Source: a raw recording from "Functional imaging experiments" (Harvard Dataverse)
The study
Two-photon imaging of one mushroom body output neuron type per fly (MBON03, MBON04 or MBON22) in 27 tethered Drosophila. Each has five 5-minute trials: alone, before, during, and 1 h and 2 h after a second fly enters the arena. The alone trial is the fly's control.

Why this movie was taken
It is the third trial ("during", second fly just let in) of one adult female, single-housed (inferred from the label "iso"), head-fixed on an air-supported ball. Neurites of MBON22 (MBON-calyx) express GCaMP6s and tdTomato. Three panels show one field: top, green, GCaMP6s (calcium); middle, GCaMP6s dF/F, black (0 or less) through purple and orange to pale yellow (2.5 or more), F0 being each pixel's 20th percentile; bottom, magenta, tdTomato, a calcium-insensitive structural marker. Single plane, 0.386 µm/pixel, orientation unknown; 300 frames, 1.00 s apart, each the mean of 8 raw frames, aligned on tdTomato and smoothed. Focal drift, deformation and bleaching are uncorrected, so changes shared with tdTomato may not be calcium. The authors excluded the first minute because scanning onset appeared to affect fluorescence. No timed stimulus; walking and encounters are not shown. The recording was not chosen for its content and may be uneventful.

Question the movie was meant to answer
What is the calcium activity of MBON22 neurites when a second fly has just entered the arena, compared with the same fly's other trials?

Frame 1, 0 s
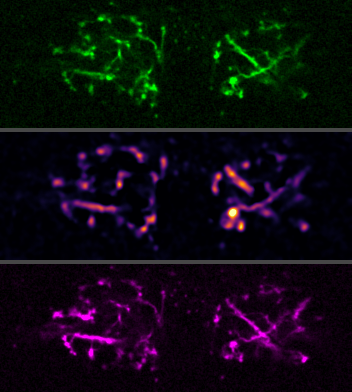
MBON22 is a mushroom body output neuron, known from other work as one cell per hemisphere. Its dendrites lie in the calyx, posterior pedunculus and ventral lateral horn, and its terminals reach the crepine of both hemispheres (PMC4273437). In the calyx, projection neurons carry odour and other sensory signals to Kenyon cells, and MBON22 probably pools local signals there. The two separate arbors here, of thicker branches, fine twigs and bead-like swellings, probably flank the midline. Their centres lie only about 60 µm apart, which, with the beads, may fit bilateral crepine terminals better than the two calyces; if so, each arbor could hold axons of both cells. When excitation opens calcium entry, GCaMP6s brightens and fades over seconds, so this records slow activity rather than single spikes. tdTomato marks the same neurites regardless of calcium. The experiment asks whether a newly arrived fly changes this output.

At the start, GCaMP6s in most neurites of both arbors sits above its own low-end level for this trial. The largest rise is in a rounded swelling at the lower, midline-facing edge of one arbor, while several branches rich in tdTomato show only modest dF/F, so brightness alone does not set the pattern. The widespread elevation could be shared calcium, but this is the excluded first minute, and scan onset or later bleaching could also produce it. It cannot yet be credited to the other fly.

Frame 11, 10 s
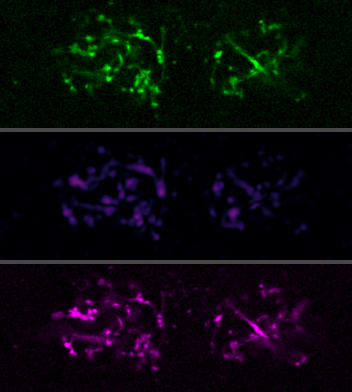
MBON22's elevated GCaMP6s signal decays in both arbors together, in two phases that probably have different causes. Over the first 5 s, GCaMP6s falls by about 20% along nearly all neurites, with a steep drop by 2 s, while tdTomato keeps the same branch pattern and dims by only 5 to 13%. Bleaching or a small focal shift can therefore explain part of the fall, but not all of it. Calcium being cleared by pumps and exchangers after an earlier rise would fit, as would a GCaMP6s-specific transient at scan onset. The same fly's alone trial opens with a similar GCaMP6s fall while tdTomato holds steady, which favours scan onset and shows that no second fly is needed.

From about 7 s, the optical section itself moves through the tissue. The long branch of one arbor and the rounded swelling of the other fade in tdTomato too, while twigs and beads near the midline-facing side of the first arbor come into view in both channels. Their new dF/F is thus probably neurite entering the plane rather than local activation, and the swelling's late fall is partly lost focus. Nothing here points to a response to the other fly.

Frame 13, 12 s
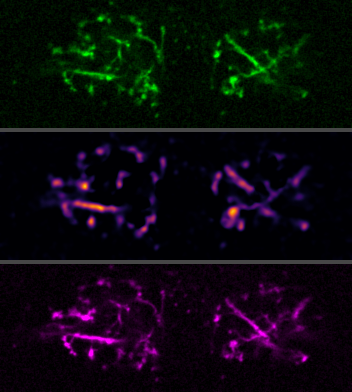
MBON22's tissue probably slides back through the optical section, so the same neurites return rather than the cell plainly becoming active. The long branch of one arbor and the rounded swelling of the other, which had both faded, sharpen again in tdTomato and GCaMP6s together, and dF/F climbs there. The twigs and beads near the first arbor's midline-facing side meanwhile lose signal in both channels. This reversal supports the earlier reading of the change from 7 s as displacement. A shift back within 2 s suggests brain movement, perhaps from the fly's walking or muscle contractions, more than slow drift.

The swelling recovers mostly by 11 s, whereas the long branch keeps brightening to 12 s, as expected if they lie at different depths. A real calcium rise could be superimposed, since both arbors gain dF/F together, but tdTomato's matching gains mean it cannot be separated here or credited to the other fly.

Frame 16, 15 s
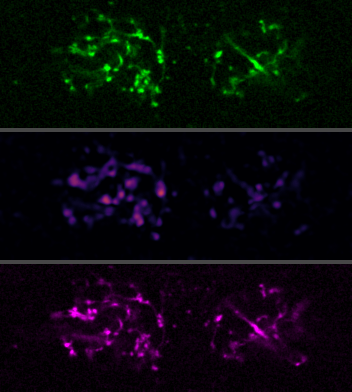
MBON22's tissue probably slips back out of the plane, so these changes look like a second displacement rather than one arbor quieting while another wakes. The long branch of the first arbor dims from 13 s and is only a blur by 15 s, in tdTomato and GCaMP6s alike. The other arbor's rounded swelling stays bright until 14 s, then fades in both channels within a second. At the same time, curved twigs and bead clusters sharpen in the first arbor in both channels, so their new dF/F probably marks neurite entering focus.

The long branch was the last to return and is now the first to leave, while the swelling returned earlier and stays longer. That order fits two depths crossed in reverse, and strengthens the movement explanation. In the second arbor, the thick straight branch keeps a segment bright in both channels with only modest dF/F, giving no sign of a strong calcium rise there. A smaller real decline elsewhere cannot be excluded.

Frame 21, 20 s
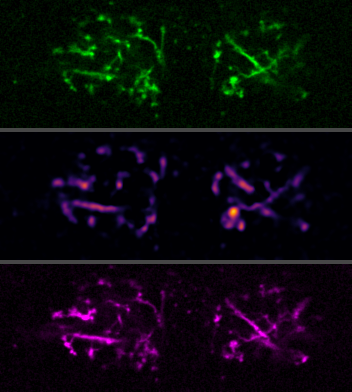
MBON22's tissue holds its displaced position for about 4 s, then probably jumps back through the optical section within a second, so the sudden 20 s pattern is not good evidence of a calcium burst. From 15 to 19 s, both arbors keep nearly the same branches in tdTomato. Meanwhile dF/F in the first arbor's beads eases slightly, mostly by 17 s. tdTomato in the same beads eases too, while the other arbor's swelling regains a little of both signals, so a small focus change explains this better than calcium clearance.

At 20 s the long branch and the other arbor's rounded swelling reappear together in GCaMP6s and tdTomato, along with a thin branch crossing the thick straight one, while many of the first arbor's beads fade or blur in both channels. A return to much the same view after a stable pause suggests that the brain settles back toward a favoured position, perhaps with posture or muscle contraction. The swelling again has the highest dF/F, but a real rise there cannot be separated from refocusing, or credited to the other fly.

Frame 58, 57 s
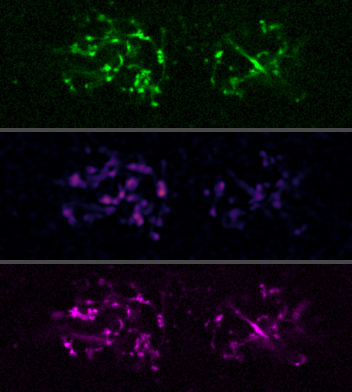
MBON22's neurites keep moving in and out of the optical section, so the apparent surges and collapses of activity here probably reflect mainly brain movement. The 20 s view lasts only until about 21 s. From 22 to 26 s the long branch and swelling are faint while the first arbor's beads partly show. At 27 s both return sharply within a second, the beads show again at 29 to 30 s, and the swelling view then persists to about 50 s. dF/F peaks at 45 to 46 s in the swelling, the long branch and part of the thick straight branch, when the long branch is also at its sharpest in tdTomato. By 51 s they fade, and by 57 s the bead clusters and curved twigs replace them in both channels.

Mixed views such as those at 26 and 51 s suggest a range of depths. Neurites often out of focus have a low F0, so their return inflates dF/F. GCaMP6s does gain slightly on tdTomato in both arbors after about 44 s, so a modest shared calcium rise remains possible, but nothing ties it to the other fly, and this is still the excluded minute.

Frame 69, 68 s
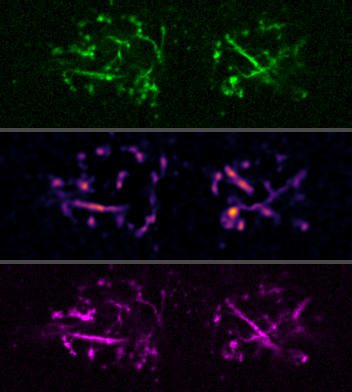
MBON22 shows little calcium change while its tissue holds nearly still, then the brain probably shifts again and different neurites fill the optical section. At 60 s the first arbor's innermost bead brightens by over half as its tdTomato rises similarly, which marks the last step of the arrival in focus. From there to 64 s both arbors keep the same branches, and GCaMP6s stays flat relative to tdTomato, so this stretch gives no sign of a large calcium transient.

By 65 to 66 s those beads dim or blur while the long branch, the second arbor's swelling and more of the thick straight branch return in both channels, so this switch is refocusing. Between 66 and 68 s dF/F climbs again in both arbors, but tdTomato in the long branch, the swelling and the straight branch's outer length rises by about half, as much as GCaMP6s does. A shared calcium rise on top would have to be small. The excluded minute has ended, yet displacement persists, and nothing links these changes to the other fly.

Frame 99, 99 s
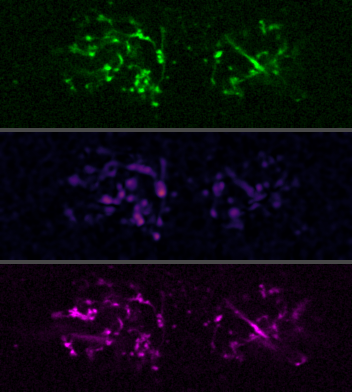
MBON22 probably undergoes a modest shared calcium rise here, beneath dF/F changes that are mostly displacement. From 68 to 87 s both arbors broadly keep the swelling and long-branch view. The long branch and the straight branch's outer length flare at 72 s and again at 79 to 80 s, but tdTomato in them sharpens at the same moments, so these are short excursions in depth. The swelling instead peaks at 77 s, between those excursions, so the changes are not one signal.

At 88 to 89 s the view is displaced and dF/F dips. By 90 to 95 s the earlier branches return. Compared with 72 s, when tdTomato shows nearly the same view and total signal, GCaMP6s at 92 s is about 15% higher in both arbors, more than depth or bleaching readily explains. GCaMP6s drops back relative to tdTomato by 97 s, which calcium clearance would fit, though displacement resumes then. By 99 s the long branch and swelling blur in both channels while the first arbor's bead clusters sharpen. The rise is small, and without behaviour it cannot be linked to walking or the other fly.

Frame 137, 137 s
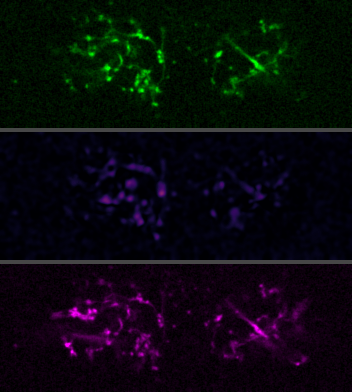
MBON22's tissue probably moves further along the displacement seen at 99 s, but jumps back several times, so the brighter beads are not good evidence of a calcium burst. At 105 to 107 s dF/F rises in the first arbor's beads and curved twigs while the second arbor's straight branch and swelling lose theirs. At 109 s the pattern flips within about a second: the long branch and swelling return sharply in both channels and the beads vanish. The view then drifts back, with beads strong again from 117 to 124 s and from 128 to 131 s, interrupted by similar brief flips at 126 and 132 s. These opposite, reversible changes fit a tilt or depth shift better than one signal shared by both arbors.

By 137 s tdTomato closely matches the 99 s view, yet dF/F is lower in both arbors, notably in the first arbor's outer and midline-facing beads. GCaMP6s has fallen by about 10% and tdTomato by about 5%, so half of this loss may be bleaching or focus, and any real calcium decline is small. Nothing links it to the other fly.

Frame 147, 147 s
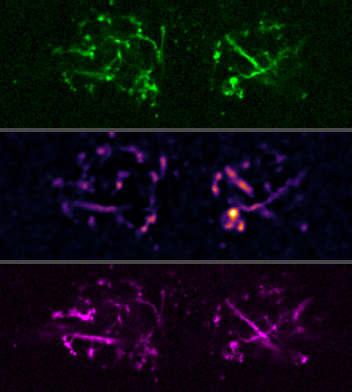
MBON22's tissue probably moves back and forth through the optical section, perhaps with a small calcium rise on top. The second arbor's swelling, its thin crossing branch and the first arbor's long branch begin to return by 139 s. They sharpen in tdTomato and dF/F at 142 s, recede at 144 s as bead clusters reappear, then return at 147 s to nearly the 142 s view and dF/F. Most of the apparent surge is therefore refocusing, again inflated by low F0.

Views at similar depth are more informative. At 140 and 145 s, tdTomato shows nearly the same branches, yet dF/F is higher at 145 s in the swelling, long branch and several twigs of both arbors. That fits a modest shared calcium rise after 140 s, although a small remaining depth difference could contribute. Bleaching cannot produce such a rise, so it becomes a less convincing sole explanation for the low signal at 137 s. Without the fly's behaviour, the rise cannot be linked to walking or the other fly.

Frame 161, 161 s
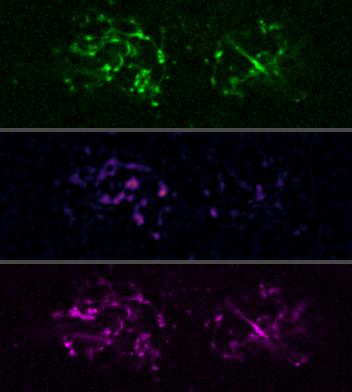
MBON22's falling signal probably comes mostly from tissue movement, with little evidence of real calcium decline. The raised signal holds from 147 to 150 s, then by 151 to 152 s dF/F falls in the second arbor's swelling and straight branch and in the first arbor's long branch and twigs. tdTomato keeps the same branches but dims with them, by a quarter in the long branch and 15 to 20% across each arbor, so displacement and overall dimming explain most of the fall. At 152 s both channels also darken in the tissue-free background for a single frame. By 154 s the GCaMP6s-to-tdTomato balance is back near its earlier level, so lasting calcium clearance is not shown here. The earlier rise may simply have persisted or eased slowly.

From 154 s the tissue shifts: the swelling and long branch blur in both channels as the first arbor's beads and curved twigs sharpen. The swelling partly returns at 157 to 160 s. By 161 s the second arbor has little dF/F left and the first arbor's beads gain it, an opposition better explained by refocusing than by local activation. Neither change can be tied to the other fly.

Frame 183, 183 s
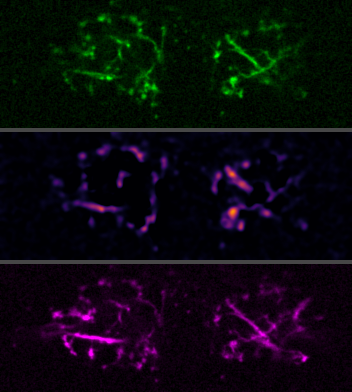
MBON22's calcium probably changes little here, while its tissue jumps between depths. From 161 to 165 s the shift finishes: the first arbor's long branch fades further in tdTomato while its beads gain dF/F. At 166 s the swelling and long branch flash back in both channels as the beads vanish, and the beads recover by 168 to 169 s. They then climb slowly to 175 s with little change relative to their tdTomato. At 176 s the long branch and the second arbor's swelling replace them for about a second. The beads return by 177 to 178 s, and the long branch and swelling again by 182 to 183 s.

Matched views are the best test. At 165 and 179 s, tdTomato and bead dF/F are nearly the same, which argues against a lasting calcium change or much bleaching between them. At 183 s the swelling resembles its 176 s level, whereas the long and straight branches have higher dF/F. Both are also stronger in tdTomato, so refocusing explains that gain. Such quick reversals suggest posture or muscle contraction rather than drift, but nothing ties them to the other fly.

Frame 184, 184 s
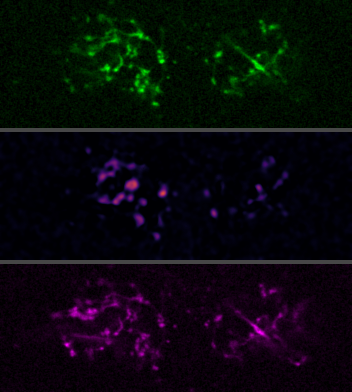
MBON22's tissue probably jumps back to the other depth within one second, so this is a change in which neurites are sampled rather than one arbor quieting while the other activates. The first arbor's long branch and the second arbor's swelling lose nearly all their dF/F as they dim or blur in tdTomato too. Meanwhile the first arbor's beads and curved twigs, and a few small beads in the second arbor, sharpen in both channels and gain dF/F.

The speed supports this: GCaMP6s usually takes a second or more to fade after strong activity, so calcium clearance alone would be unlikely to empty the swelling this fast. The middle of the second arbor's straight branch stays sharp in both channels with little dF/F at either time, giving no sign of a strong calcium rise there. A small real change could be hidden by the jump, and nothing ties it to the other fly.

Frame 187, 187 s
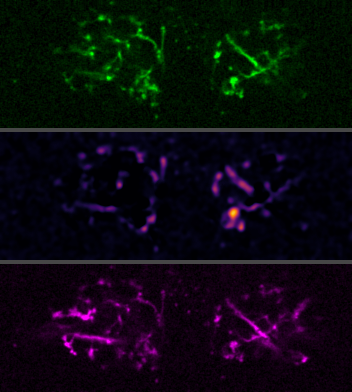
MBON22's tissue probably slides back through the optical section in two steps, so the second arbor's apparent activation is mostly refocusing. By 185 s bead dF/F falls in the first arbor while tdTomato keeps most of the same branches. A midline-facing twig and part of the swelling's cluster are just beginning to show, so this looks like an intermediate depth, although a small calcium decline could add to it. By 186 s the swelling, the thin crossing branch, the straight branch's outer length and the first arbor's long branch sharpen in both channels as the beads and curved twigs blur.

Speed is less telling here than at 184 s, because GCaMP6s can rise within a second; the matching tdTomato change carries the argument. Once the tissue settles, from 186 to 187 s, dF/F is nearly level, with only a slight gain in the swelling. That gives no sign of a large ongoing calcium rise, and nothing ties this to the other fly.

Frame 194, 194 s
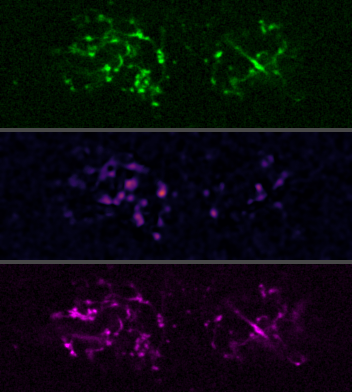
MBON22's tissue probably slides through the optical section over several seconds, so the second arbor's apparent quieting is again mostly a change in which neurites are sampled. Both arbors hold nearly level dF/F from 187 to 189 s; the swelling's slight peak at 188 s is too brief to count as a transient. By 190 to 191 s the swelling and the first arbor's long branch weaken in tdTomato and GCaMP6s, while a forked midline-facing branch and nearby beads gain dF/F. This intermediate view holds to 192 s. The swelling then loses most of its dF/F at 193 s, and by 194 s the first arbor's beads and curved twigs dominate.

Unlike the one-second jump at 184 s, this fall is slow enough for calcium clearance to contribute in principle. However, the swelling's GCaMP6s falls by only about as much as its tdTomato, and the beads gain as it fades. Displacement is therefore the better explanation, and nothing ties it to the other fly.

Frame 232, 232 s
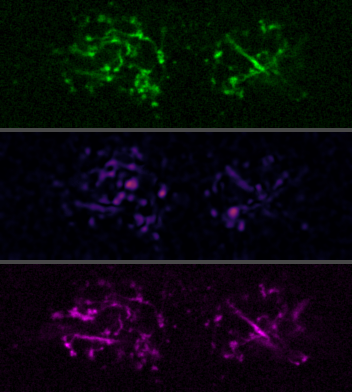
MBON22's tissue probably keeps shuttling through the optical section, so the arbors' alternating signals are mostly neurites entering and leaving the plane. The first arbor's beads peak at about 195 s, ease to an intermediate view by 198 to 202 s, and return strongly at 204 to 205 s. From 207 to 212 s, and again at 214 s, the swelling and straight branch replace them in both channels, with a brief dip at 213 s as many first-arbor twigs and beads rise. By 217 to 225 s beads and curved twigs regain the view. The long branch and swelling flash back at 226 to 227 s, and the beads peak again at 231 s, each time with matching tdTomato. These opposite swings argue against one shared calcium signal.

At 232 s beads and curved twigs persist more weakly beside a returning long branch and swelling. Because each frame averages about a second, movement within it could blend two depths, so this mixture need not mean joint activation. An intermediate depth or tilt would also fit. No clear large calcium transient stands out, and nothing ties these changes to the other fly.

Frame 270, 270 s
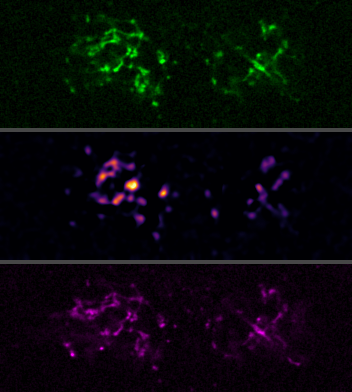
MBON22's tissue probably shuttles between depths and settles only briefly, so the first arbor's bright beads are not good evidence of a calcium burst. The beads peak at 235 to 236 s, and the swelling and long branch partly return from 241 to 247 s with the forked midline-facing branch as bead dF/F falls. By 251 s the beads regain signal. By 255 to 259 s they and the curved twigs dominate, while the long branch, the swelling and the straight branch's outer length are lost or blurred in tdTomato and GCaMP6s. Some fine second-arbor branches gain dF/F too, so displacement samples new neurites on both sides.

The bead view is not continuous. At 261 s bead dF/F falls to about a quarter as the swelling partly reappears, and at 266 to 267 s it falls to about half, each time with matching tdTomato loss and recovery within a few seconds. At 269 to 270 s the brightest bead exceeds its earlier peak, and its tdTomato is higher too. Low F0 exaggerates these dF/F swings. No transient independent of depth stands out, although sustained elevation remains possible, and nothing ties the changes to the other fly.

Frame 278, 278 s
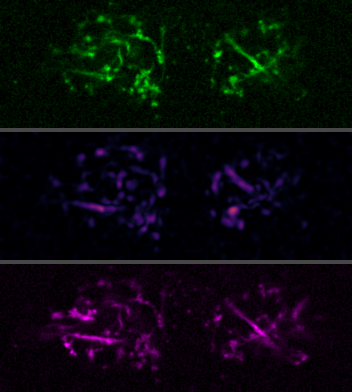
MBON22's calcium probably stays nearly steady to 276 s, before its tissue jumps to another depth. The first arbor's beads keep almost the same dF/F while tdTomato holds the same branches, with only a slight flicker at 274 s. Together with the start of this view at 269 s, that makes about 8 s without a clear transient, although sustained elevation remains possible.

By 277 s the long branch, the second arbor's swelling and the straight branch's outer length return in both channels, while some bead dF/F remains. This mixture could be an intermediate depth or movement within the averaged second. By 278 s the beads have lost nearly all their dF/F and the returning neurites gain slightly, so most of the apparent collapse is refocusing, though calcium clearance could contribute. The long branch is strong in tdTomato but only modest in dF/F, giving no sign of a strong calcium rise there. Nothing ties the change to the other fly.

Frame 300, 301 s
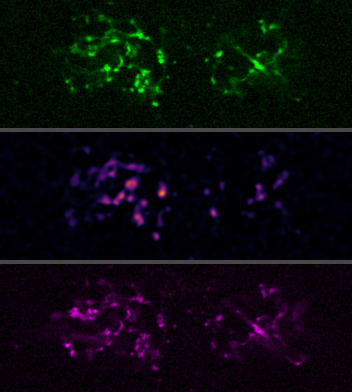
MBON22's tissue probably keeps shuttling through the optical section until the recording ends, so the alternating activity of the two arbors is mostly a change in which neurites are sampled. By 283 s the first arbor's beads and curved twigs replace the long branch and the second arbor's swelling in both channels. At 286 s an intermediate view with weak dF/F appears, and by 290 s the swelling peaks as tdTomato sharpens there too. A forked midline-facing branch then accompanies the weaker swelling, with dF/F nearly level from 294 to 297 s, before the bead view returns by 301 s.

The beads have nearly the same dF/F at 283 and 301 s, with closely matching tdTomato, which argues against a lasting calcium change or much bleaching between them. A small rise at 290 s could be hidden by refocusing. Within this trial, nothing ties MBON22 activity to the other fly; the alone trial would have to be compared at matched depths.

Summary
MBON22, known from other work, has dendrites in the calyx, pedunculus and lateral horn, and sends terminals to the crepine of both hemispheres (PMC4273437). Calcium entering its neurites brightens GCaMP6s over seconds, while tdTomato marks the same neurites regardless of calcium. The two arbors, about 60 µm apart, probably flank the midline and may be those bilateral terminals.

GCaMP6s started high in both arbors and fell by about 20% over 5 s, more than tdTomato did; the alone trial opens with a similar fall, which favours scan onset. From 7 s, the tissue repeatedly shifted through the optical section. One view showed the first arbor's long branch and the second's swelling (0, 147 s); another showed first-arbor beads and curved twigs (57, 195, 301 s), with intermediates between. Many visits lasted only a second or two (109, 126, 166, 176, 261 s). tdTomato changed with these switches, so most apparent surges were probably refocusing. Still stretches, such as 60–64 and 269–276 s, showed no clear transient. The best candidates for real calcium change are modest rises shared by both arbors, near 90–95 s and after 140 s.

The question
The movie answers partly. After the excluded minute, MBON22 showed no large, unambiguous calcium transient shared by both arbors at matched depth. Where tdTomato views match, GCaMP6s was about 15% higher at 92 than at 72 s, and about 10% higher at 145 than at 140 s after allowing for tdTomato. The fall at 151–152 s was mostly shared with tdTomato and is not good evidence of clearance. Matched bead views at 165 and 179 s, and at 283 and 301 s, argue against lasting change within each pair. Over the trial, GCaMP6s gained on tdTomato, but it also did in the alone trial, so tdTomato bleaching or drift is a likelier cause than the second fly.

Against the same fly's other trials, depth-adjusted shared fluctuations were small throughout: about 4% (standard deviation) here and 2–3% elsewhere. This single-fly difference is too small, and too exposed to imperfect depth matching, to credit to the second fly. Abrupt displacement was commoner here than in the alone trial, but less common than in the trial before the fly entered or in the later ones, so it gives no clear link to the encounter. Absolute calcium levels cannot be compared, because each trial has its own F0 and contrast.

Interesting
First, both arbors rose together near 90–95 s and after 140 s. If they are bilateral terminals, one cell could reach both sides; shared input or behavioural state would also fit. In other work, brain activity rises globally when flies walk (PMC6395010). Confidence is low to moderate. Fast volumetric imaging with tdTomato correction and behaviour video could test this.

Second, the tissue lingered at certain depths and often jumped within a second (184 s). Displacement is very likely; its cause is a guess, perhaps posture, walking or muscle contraction. Aligning tdTomato-derived depth with ball rotation and leg or proboscis video, across all trials, would test it and show whether the second fly changes movement.

Third, the GCaMP6s-to-tdTomato balance differs among neurites: the second arbor's thin crossing branch is relatively rich in GCaMP6s, its outer branch in tdTomato (0, 147 s). Resting calcium might differ between compartments, but uneven reporter distribution or an additional labelled neuron is as likely. The contrast is clear, the meaning uncertain. Single-cell labelling, compartment markers and calcium-saturating calibration would help.

